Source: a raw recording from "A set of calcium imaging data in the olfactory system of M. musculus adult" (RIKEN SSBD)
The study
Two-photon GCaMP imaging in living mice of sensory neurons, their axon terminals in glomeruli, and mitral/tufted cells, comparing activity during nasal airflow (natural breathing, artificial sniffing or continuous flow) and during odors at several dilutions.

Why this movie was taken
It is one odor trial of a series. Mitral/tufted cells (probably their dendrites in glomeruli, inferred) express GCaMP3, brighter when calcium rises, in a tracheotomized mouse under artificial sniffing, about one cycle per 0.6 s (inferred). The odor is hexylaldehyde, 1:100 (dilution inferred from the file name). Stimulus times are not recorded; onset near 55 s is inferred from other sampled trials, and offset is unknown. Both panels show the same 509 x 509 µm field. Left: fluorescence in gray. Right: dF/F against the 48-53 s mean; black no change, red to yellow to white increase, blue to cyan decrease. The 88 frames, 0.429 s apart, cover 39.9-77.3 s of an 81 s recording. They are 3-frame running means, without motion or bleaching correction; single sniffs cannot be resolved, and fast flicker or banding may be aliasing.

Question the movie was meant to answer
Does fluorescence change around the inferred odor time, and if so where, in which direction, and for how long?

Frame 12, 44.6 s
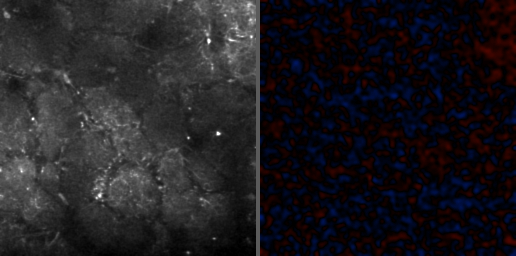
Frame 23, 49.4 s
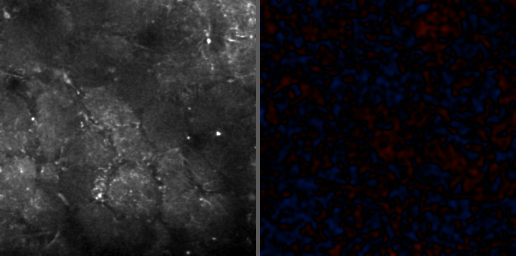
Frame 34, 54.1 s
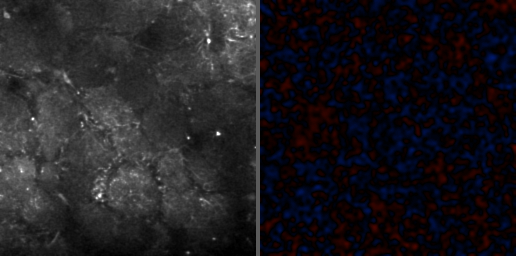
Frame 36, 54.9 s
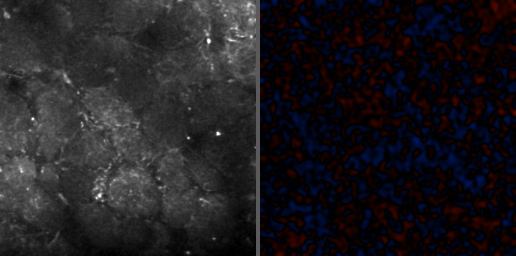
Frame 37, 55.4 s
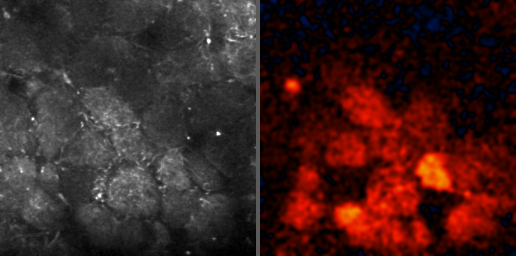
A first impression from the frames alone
Odor silences tufts that carry the clearest slow beat, and the beat returns as they recover. Seen: the patch waxes about every 1.5 s before odor, falls below reference from 55.8 s while its neighbors rise, reaches about -30% by 67.4 s with no beat, and recovers to about -7% by 76.9 s with the beat back in nearly the same phase (values from the notes). Established: airflow can drive olfactory sensory neurons, and a 0.6 s cycle sampled every 0.429 s aliases to about 1.5 s. Inference: the odor state removes both tonic and sniff-locked drive in a glomerulus that hexylaldehyde does not excite. Lateral or presynaptic inhibition, antagonism at the receptor, or a changed airflow when the odor valve opens could each do this, and they differ greatly in meaning.

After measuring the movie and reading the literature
Odor nearly erases one glomerulus's sniff rhythm
In one mouse, in three of three trials, a cluster of nerve endings in the smell center that pulses with each artificial sniff goes dim and nearly stops pulsing while an odor is on, then brightens and pulses again, but it is untested whether the odor itself or a change in airflow does this.

The controls that would name a cause (blank valve, airflow off, logged sniffs, sensory-terminal imaging) are absent. What follows is seen in one glomerulus, in three of three trials, in one animal.

Each glomerulus collects sensory axons carrying one receptor, and the tufts of mitral and tufted cells read them out. Airflow alone can pace this pathway: in tracheotomized rats the bulb's slow rhythm follows nasal flow and disappears without it. Here one glomerulus at the right edge shows such a rhythm clearly and nearly loses it during hexylaldehyde.

The slow 1.5 s beat is a stroboscopic image of the sniff cycle. Its frequency folds to 0.600-0.601 s in all three trials. Because lower rows are scanned later, phase shifts down the image, by -214 to -240 degrees: short of the -258 predicted for a 0.6 s rhythm, but opposite to a real 1.5 s rhythm (+103). The running mean passes only 19% of this rhythm, so its true size, perhaps ±14%, is inferred.

Before odor, this patch has the strongest beat of 64 tiles in each trial. Its fluorescence then falls by about a third and its beat by 91-92%, from 2.5-2.7% to 0.21-0.23%; no equally short pre-odor stretch drops below 2.3%. A small remainder, possibly scattered light, means silence is not proven. By 73-77 s the beat is 1.6-2.4%, within about 30 degrees of its earlier phase. Motion is below half a pixel, and neighbors change in the opposite direction. The averaging is the same throughout, so it cannot create the difference.

The sniff cycle did not stop: the adjacent glomerulus beats at 2.4-2.5% in the same window, near its former phase, in all three trials. But weaker airflow is not excluded. Two other regions the odor does not keep excited also lose their beats, one in three of three trials and one in two of three, and the glomerulus I first took as evidence of unchanged air-driven input beats in nearly opposite phase during odor, so it is odor-driven. One of the regions loses its beat with its mean only 3-5% down, so beat and resting level are not always a single quantity. Across the field, beat strength does not predict suppression.

The best reading, about 50%, is reduced excitatory input during odor. Suppressed tufts elsewhere nearly always showed reduced glutamate (PMC8059884), the nearest paper I opened. Receptor inhibition, presynaptic inhibition, lateral inhibition and altered airflow remain open; onset order differs between trials.

The source paper could not be read; the file name points to Fig. S4A-B. Odor suppression and airflow-driven sniff-locking are both in print. What remains new is modest: the loss and phase-preserved return of a resting sniff rhythm in the same glomerulus, not found in the passages read.

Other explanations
(1) Lateral or feedforward inhibition acting on mitral/tufted dendrites, about 30%. FOR: most neighbors are strongly excited; several non-excited regions lose beats; in main P1 leaves its beat about 0.9 s after neighbors rise. AGAINST: order differs in other3 (55.8 s, within a frame of neighbors) and is unclear in other2; PMC8059884 found little evidence for it.

(2) Weaker or changed airflow when the odor valve opens, about 12%. FOR: no blank trial; P3 and BRoff lose beats too; rhythm in odor-excited glomeruli could survive weaker flow. AGAINST: the cycle plainly continues. I withdraw my earlier counter-example BRc: it keeps amplitude (1.7-3.1%) but at a phase 164-176 deg from before in all three trials, so it is odor-driven and says nothing about air-driven input.

(3) Sensory-neuron adaptation or depolarization block, about 5% for P1. AGAINST: no initial rise seen. More plausible for P3, P7 and the diamond, which first rise by +54 to +177%.

(4) Motion, focus, bleaching, display or running-mean artefact, about 3%. The running mean keeps 19% of the beat before, during and after alike, and the same filter leaves beats in TR; it could not create the difference. It does enlarge uncertainty in the true amplitude and onset.

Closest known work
NEAREST OPENED: PMC8059884 (glutamate and calcium in mitral/tufted tufts). Same: suppressive glomerular calcium responses to odor, paired with reduced glutamate; receptor inhibition named as one cause. Left as new: a resting sniff beat followed through its loss and phase-preserved return in the same glomerulus. The passages read do not show this.

PMC6597857 (opened; artificial inhalation). Same: odor- and clean-air-evoked inhalation-linked suppression, its detection dependent on baseline activity. Differs: single cells, slow inhalation, suppression rare.

PMC7378796 (opened). Same: sniff-locking of sensory terminals and output neurons without odor. Differs: not silencing of a glomerulus.

PMC3027679 (opened; tracheotomized rats). Same: nasal airflow imposes the rhythm; stopping flow abolishes it. Differs: units and field potentials.

PMC13116878 (opened). Same: basal glomerular activity partly airflow-driven, permitting graded decreases. Differs: no sniff-by-sniff loss.

PMC7335155 (opened). Same: inhibitory responses at sensory terminals. Differs: mixtures.

PMC11908152 (opened). Same: suppressed mitral/tufted glomeruli. Differs: concentration series.

Economo 2016 (PMC6474342) and Xu 2020 (PMC7443284) are not in the open collection. Inagaki 2020 was not found.

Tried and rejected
- A true 1.5 s rhythm: rejected by the raster phase gradient.
- 'The strongest beaters are the ones suppressed' as a field-wide rule: tile-wise Spearman -0.10, -0.04, -0.09, none significant. Suppressed tiles have a higher median beat (1.4-1.7% against 0.44-0.54% in unchanged tiles) but are only 16-23 tiles from a few glomeruli.
- Onset order as a mechanism test: inconsistent between trials.
- Beat loss as mere dimming: 91-92% loss against a third.
- Beat proportional to fluorescence above floor, tonic signal and beat as one thing: not shown.
- BRc as proof of unchanged airflow: withdrawn after its phase proved reversed.
- A short window hiding the beat: no equally short pre-odor window is below 2.30%.

